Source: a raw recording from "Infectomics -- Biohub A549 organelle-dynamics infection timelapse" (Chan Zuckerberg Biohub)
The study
Live A549 human lung adenocarcinoma cells carrying fluorescent reporters were imaged in 3D over time on the Mantis label-free and light-sheet microscope, in three wells: uninfected (B2), dengue virus at MOI 5 (B3) and Zika virus at MOI 5 (B4), 81 fields each.

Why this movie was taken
It is one of the uninfected control fields (no virus or vehicle added), collected for comparison with the infected wells; it was not chosen for what it shows and may be uneventful. Left panel: fluorescence, green = CAAX-mScarlet (plasma membrane), magenta = H2B-IFP (nucleus). Right panel: label-free phase of the same field, one plane. No channel reports infection. 0.260 µm per pixel; 11 frames, 120 min apart, from 5 h to 25 h after the other wells were infected (taking the archive's 'hours post perturbation' as the first frame). Fluorescence is a projection that may not span the whole cell depth, reduced in size, gamma 0.7, fixed contrast; the brightest parts can saturate. No correction for bleaching, drift or focus. Fields of one well can overlap, so they are not independent replicates.

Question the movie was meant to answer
How do the shape, position, number, membrane and nuclei of uninfected A549 cells behave over these 20 h, as a baseline for the infected wells?

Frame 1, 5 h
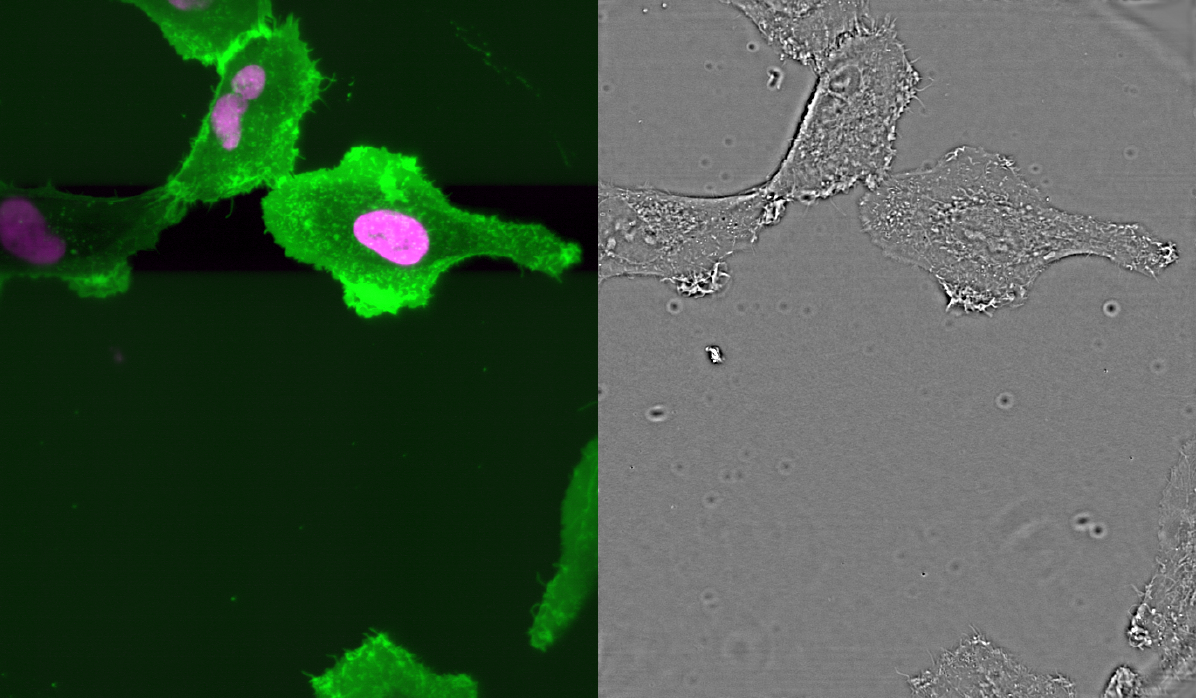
These A549 cells, derived from an alveolar epithelial adenocarcinoma, are spread thinly on the substrate at low density, so most of their edge is free to protrude. A549 cells normally crawl by actin-driven protrusion, adhesion and rear contraction, and divide roughly once a day. CAAX-mScarlet is lipid-anchored to the inner face of the plasma membrane, so it outlines the cell and brightens where membrane folds or overlaps. H2B-IFP is built into nucleosomes and reports chromatin. With no virus added, the cells should show how much shape change, movement and division occurs without infection.

At 5 h parts of about six cells are in view, all flattened, with no condensed mitotic chromatin among the visible nuclei. The central cell has broad protrusions on opposite flanks and a long, narrow process. Its brightest CAAX patch coincides with crumpled relief in phase, which suggests ruffling membrane; its direction of travel cannot be told from one frame. Its oval nucleus is intact, with dark gaps that are probably nucleoli. The neighbour it touches carries two abutting chromatin bodies, either a binucleate cell or one deeply lobed nucleus, and fine filopodia or retraction fibres fringe its edge. Faint membrane streaks on open substrate may be remnants left by cells that passed earlier.

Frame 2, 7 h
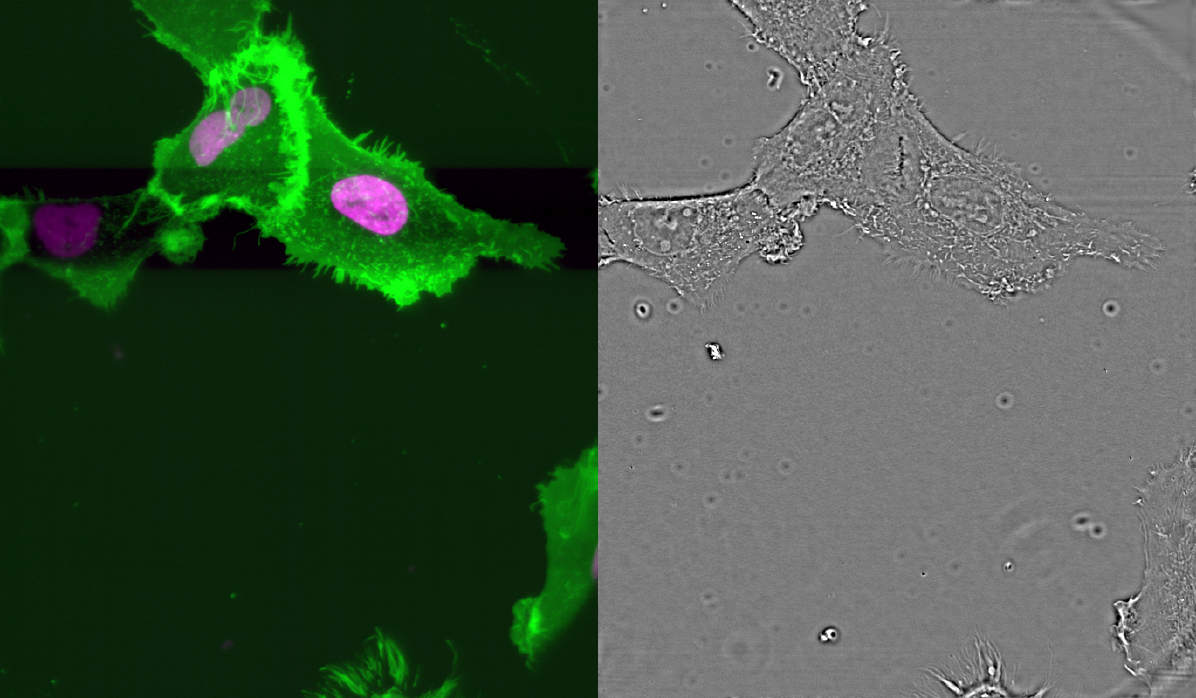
The central cell has exchanged a point-like touch for a long contact with its two-nucleus neighbour. Its upper flank protrusion is gone, its body now extends along the neighbour's side, and its nucleus has shifted about half a nuclear length toward the contact. A dense CAAX band marks the border, probably from two apposed membranes plus overlap and folding; its brightness alone does not show a mature adherens junction. Short spikes now fringe the cell's free edges, filopodia or retraction fibres left as the broad lamellae withdrew, while one ruffling patch persists on the lower flank.

The neighbour's two chromatin bodies remain paired without condensing, still compatible with two nuclei or one lobed nucleus. Membrane strands cross them, perhaps from the cell above reaching over.

The lowest cell has drawn in from its spread footprint, leaving a fan of CAAX-lined retraction fibres around a thick, curved edge that phase shows with sharp relief at the field border. This favours mitotic rounding over crawling away, but its chromatin is out of view and an interphase cell that retracts can leave similar fibres. No visible nucleus has divided.

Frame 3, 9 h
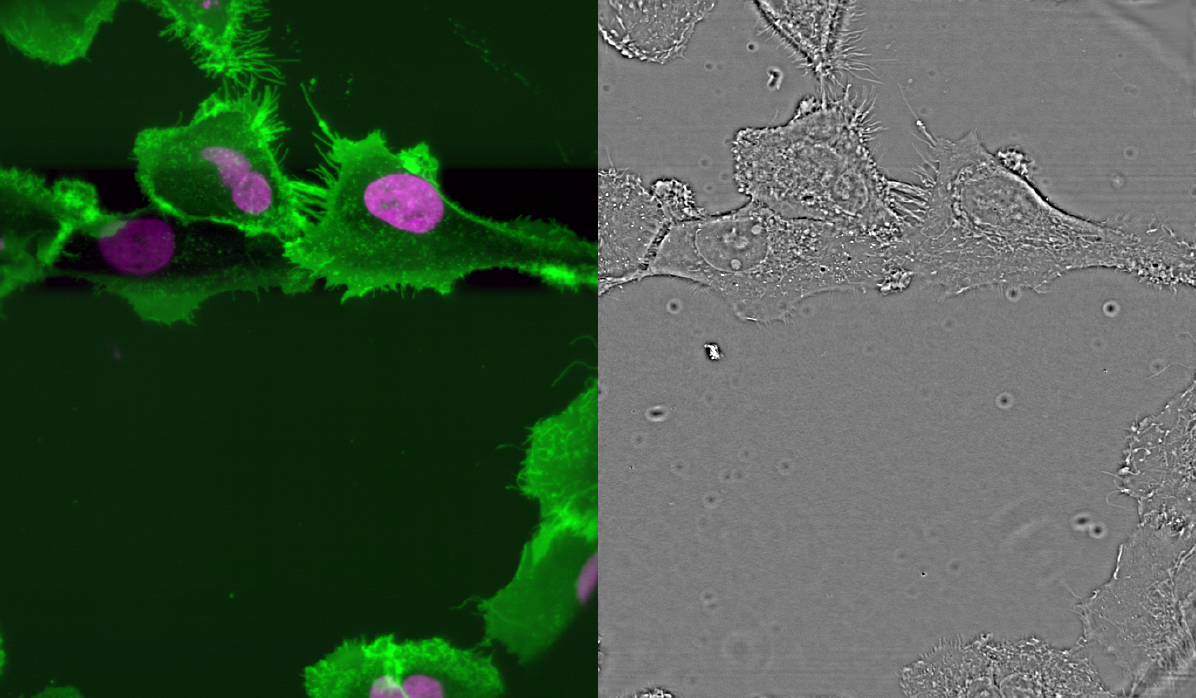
The long contact between the central cell and its two-nucleus neighbour has broken: parallel CAAX-lined fibres now bridge a gap where the dense membrane band was. These are probably retraction fibres held at remaining adhesion points, which argues against a stable junction at 7 h. The central nucleus has shifted a little under half a nuclear length away and the opposite process now runs beyond the field, so contact inhibition of locomotion is possible, though contraction by either cell could have parted them. The neighbour has also withdrawn from the cell above, leaving similar fibres.

The neighbour's chromatin bodies have reoriented while staying paired, still as either two nuclei or one lobed nucleus. The dim cell to its left has advanced about one nuclear length and extended beneath it to meet the central cell.

The lowest cell has respread over nearly the footprint it held at 5 h, now with two adjacent chromatin bodies and a CAAX-rich patch between them. After the rounding at 7 h, a division during this interval is the likeliest reading; a binucleate cell that had only retracted would look similar. No visible chromatin is condensed.

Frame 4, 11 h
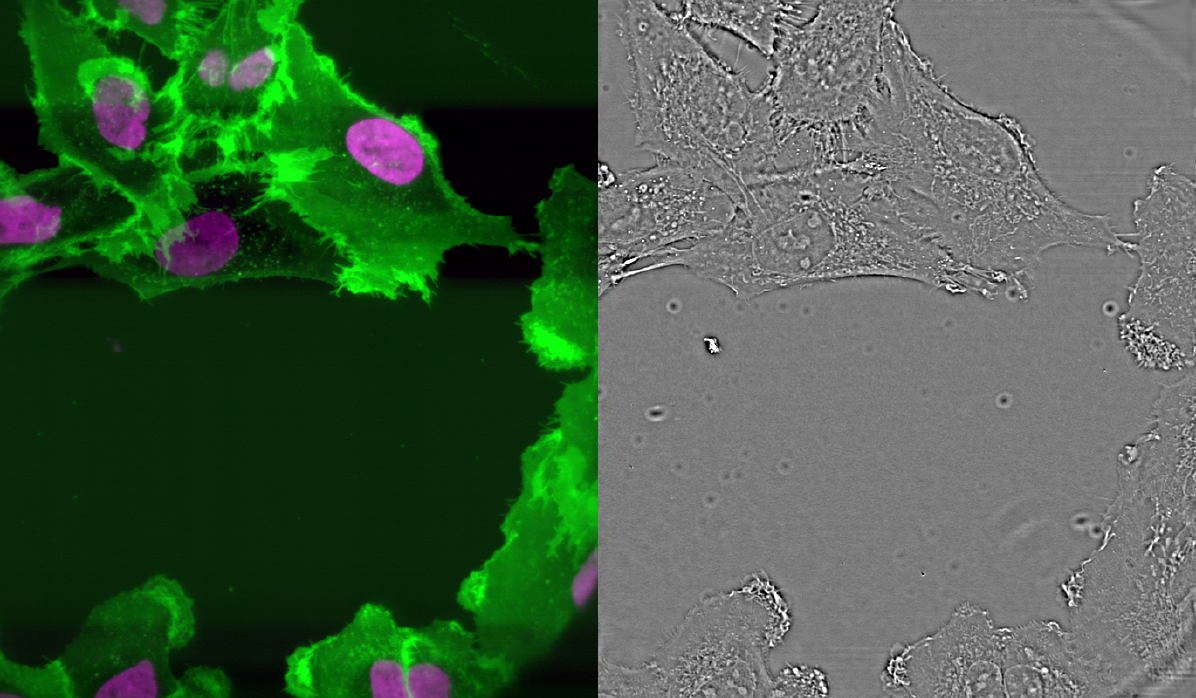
The A549 cells have gathered into an overlapping cluster, closing the fibre-bridged gap that separated them at 9 h. The central cell's nucleus has moved about two-thirds of a nuclear length up and its long process has retracted to a tapered tip joined by thin fibres to a cell arriving on the right. Its spiky, CAAX-rich front now overlaps the dim cell, whose nucleus has advanced nearly one nuclear length toward it. Any contact inhibition at 9 h was therefore not lasting.

One cell near the top now has two distinct nuclei and another a single notched nucleus. Either could be the former two-nucleus neighbour, since both lie within a two-hour crawl, so its identity is uncertain.

Between the lowest cell's two chromatin bodies, a CAAX line now runs where phase also shows a seam. This favours two abutting cells, possibly recent daughters, over the binucleate cell considered earlier, though a fold could mimic it. No chromatin is condensed; the added cells probably crawled in from outside the field.

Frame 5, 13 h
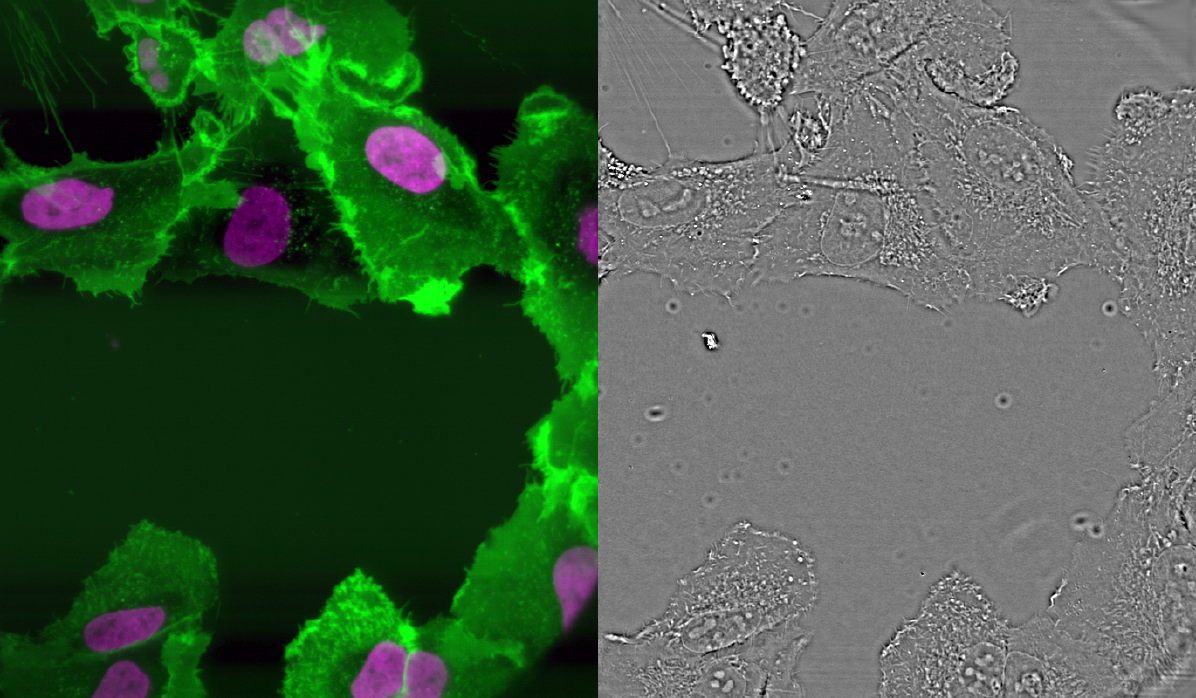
The A549 sheet is tightening by crawling, with cells pulling in from one side and spreading into contact on the other. The right-hand cell has spread toward the central cell, turning their fibre-thin link into a broad contact, while the central nucleus moved only about a quarter of its length. The dim cell's nucleus advanced about three-quarters of a nuclear length the same way and turned. CAAX puncta cluster beside it where phase shows granules, probably endosomes.

At the upper left, the spread cell with the notched nucleus is gone, and long retraction fibres cross the vacated ground. A compact cell with strong phase relief and a scalloped CAAX edge stands nearby, holding two small, unequal H2B bodies with about a fifth of the notched nucleus's signal. It is probably the same cell contracted, its raised chromatin partly missed by the projection. Detachment or death remain possible; the dim, smooth bodies do not suggest mitosis. A smaller CAAX-ringed body without H2B beside it may be a shed fragment.

The lowest pair keeps its CAAX seam, supporting two adjoining cells. A second nucleus now lies at the lower left, but crawling in and division out of view cannot be separated. No chromatin looks mitotic.

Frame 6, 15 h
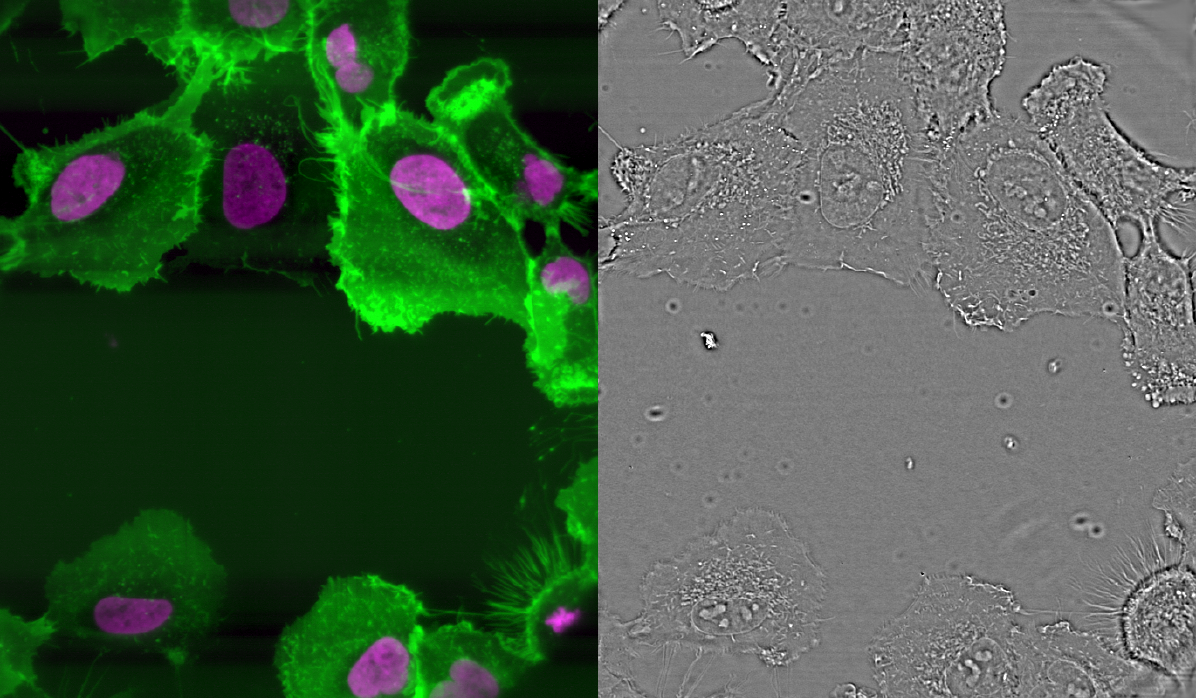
The A549 population now shows its first mitotic candidate with chromatin in view. At the lower right, where a spread cell lay at 13 h, a cell has rounded up with sharp phase relief and a fan of CAAX-lined retraction fibres, its H2B compacted into a small, dense, irregular body. This fits prometaphase or metaphase; the smooth outline without visible blebs makes apoptosis less likely.

The long right-hand cell has been replaced by two smaller cells, tapered toward each other and joined by thin membrane strands. Their nuclei cover only about 120 µm² each, against 170–330 µm² in single-nucleus neighbours, and carry similar H2B. Division within the two-hour gap is probable, but no mitotic stage was caught, and a second cell could have crawled in.

The central cell has turned its local ruffle into a broad, CAAX-rich front over open substrate, and its nucleus followed by about half a length, suggesting it is now crawling downward. In the lowest pair, the nuclei have moved apart on either side of the CAAX border, strengthening the case for two cells. The compact cell of 13 h is no longer in its place, and no H2B remains there, so its fate is unresolved.

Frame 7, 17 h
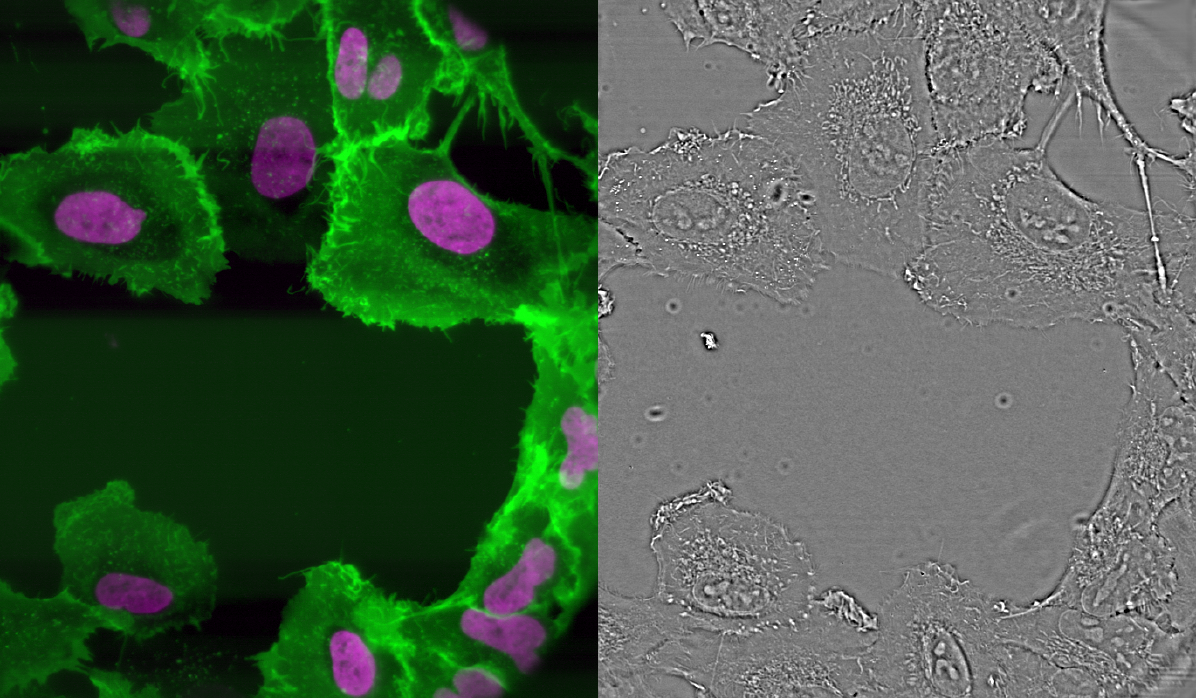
The cell that had rounded up at 15 h has probably finished mitosis and respread. Its high-relief body and compact H2B are gone, and two lobed nuclei with H2B totals within about 5% of each other now lie close together nearby, in flattened cells along the right edge of the open substrate. Anaphase fell between frames and neighbours have crowded in, so these daughters are not traced with certainty.

The smaller cells to the right have left their positions, and thin CAAX-lined fibres span the ground above. Another lobed nucleus now sits on this edge and one more is entering at the field border; either could be the lower cell, or the cell whose edge already stood there at 15 h. The central cell has spread sideways into part of the vacated space. Its lower front has not advanced and its ruffling is weaker, so the crawl suggested at 15 h has stalled at the front, although its nucleus moved on by about a third of its length.

Beside the lower-left cell, phase shows a ruffling front where fluorescence gives only CAAX puncta and a faint nucleus at the field border. The paired nuclei near the top now lie apart, unequal in size, with no CAAX border between them, which favours one binucleate cell.

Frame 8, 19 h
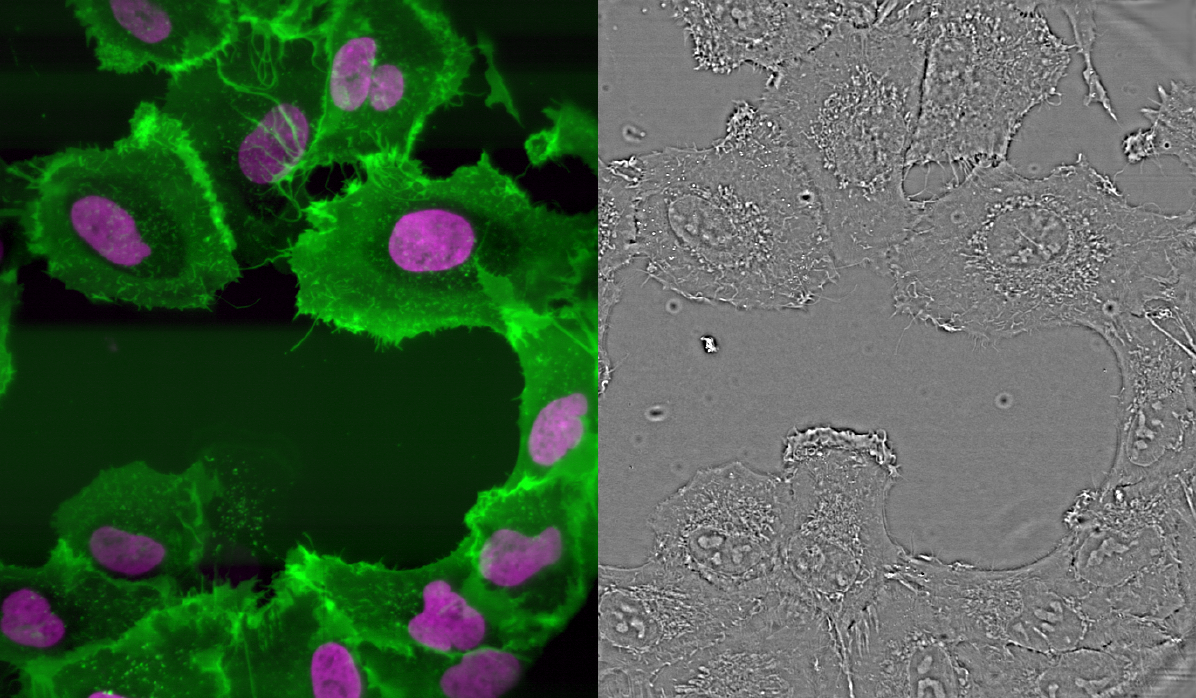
A weakly expressing A549 cell has crawled into the open substrate beside the lower-left cell. Phase shows its thick ruffling front, body and nucleolus-bearing nucleus, while CAAX shows mainly puncta (perhaps endosomes or autofluorescence) and H2B outlines the nucleus at only a few per cent of its neighbours' level. Its front was the crumpled patch there at 17 h and has advanced about 40 µm, two nuclear lengths, drawing fibres out behind it. Fluorescence alone therefore undercounts cells, although phase shows that the main open substrate of earlier frames was truly bare.

The two probable daughter nuclei on the right have moved apart. One is still lobed and the other more deeply so, while other nuclei here are lobed too, so lobing is weak evidence of recent mitosis. The cells lining the gap have smooth concave edges, probably cortical tension between adhesions.

The upper cell's unequal nuclei now touch with no CAAX border between them, still favouring a binucleate cell. A fibre-crossed gap has opened between it and the central cell. No visible chromatin is mitotic.

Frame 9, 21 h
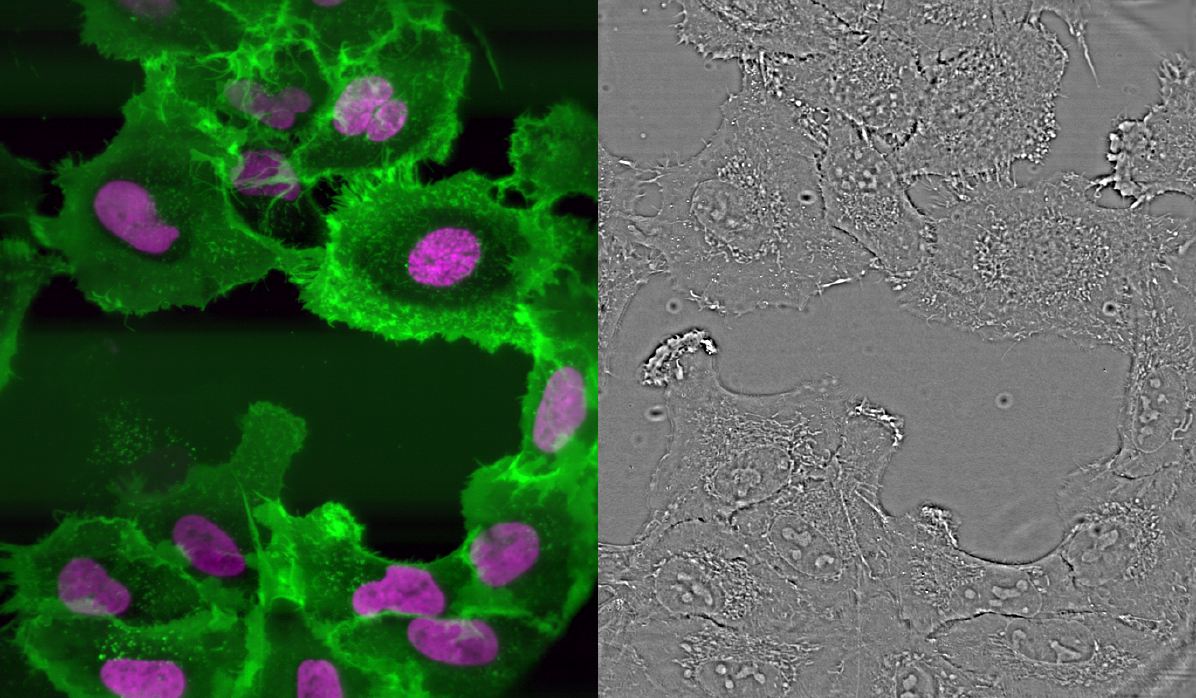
The dim A549 cell between the upper and left-hand cells has probably divided. Where one large dim nucleus lay at 19 h, two dim nuclei of about 170–180 µm² now sit about 18 µm apart, on either side of a cell border seen in phase. Together they carry the H2B of the single nucleus, as expected when one chromatin set is shared out, and both are decondensed, so mitosis fell within the two-hour gap.

The central cell is probably entering mitosis. Its nucleus has shrunk by about a quarter, H2B has sharpened into coarse clumps throughout, and the nucleoli seen in phase at 19 h are no longer distinct, which fits prophase. The cell is still spread, with short CAAX-rich ridges over its surface, so rounding has not begun. A focus difference could hide the nucleoli but would not readily explain the clumped chromatin.

The weakly expressing cell has turned and crawled about one and a half nuclear lengths, its ruffling front now facing the upper left and its CAAX puncta moving with it. The lower-left cell has probably taken its former place, sending a broad lamella into the gap. A third front ruffles nearby, so the gap is narrowing by individual crawling.

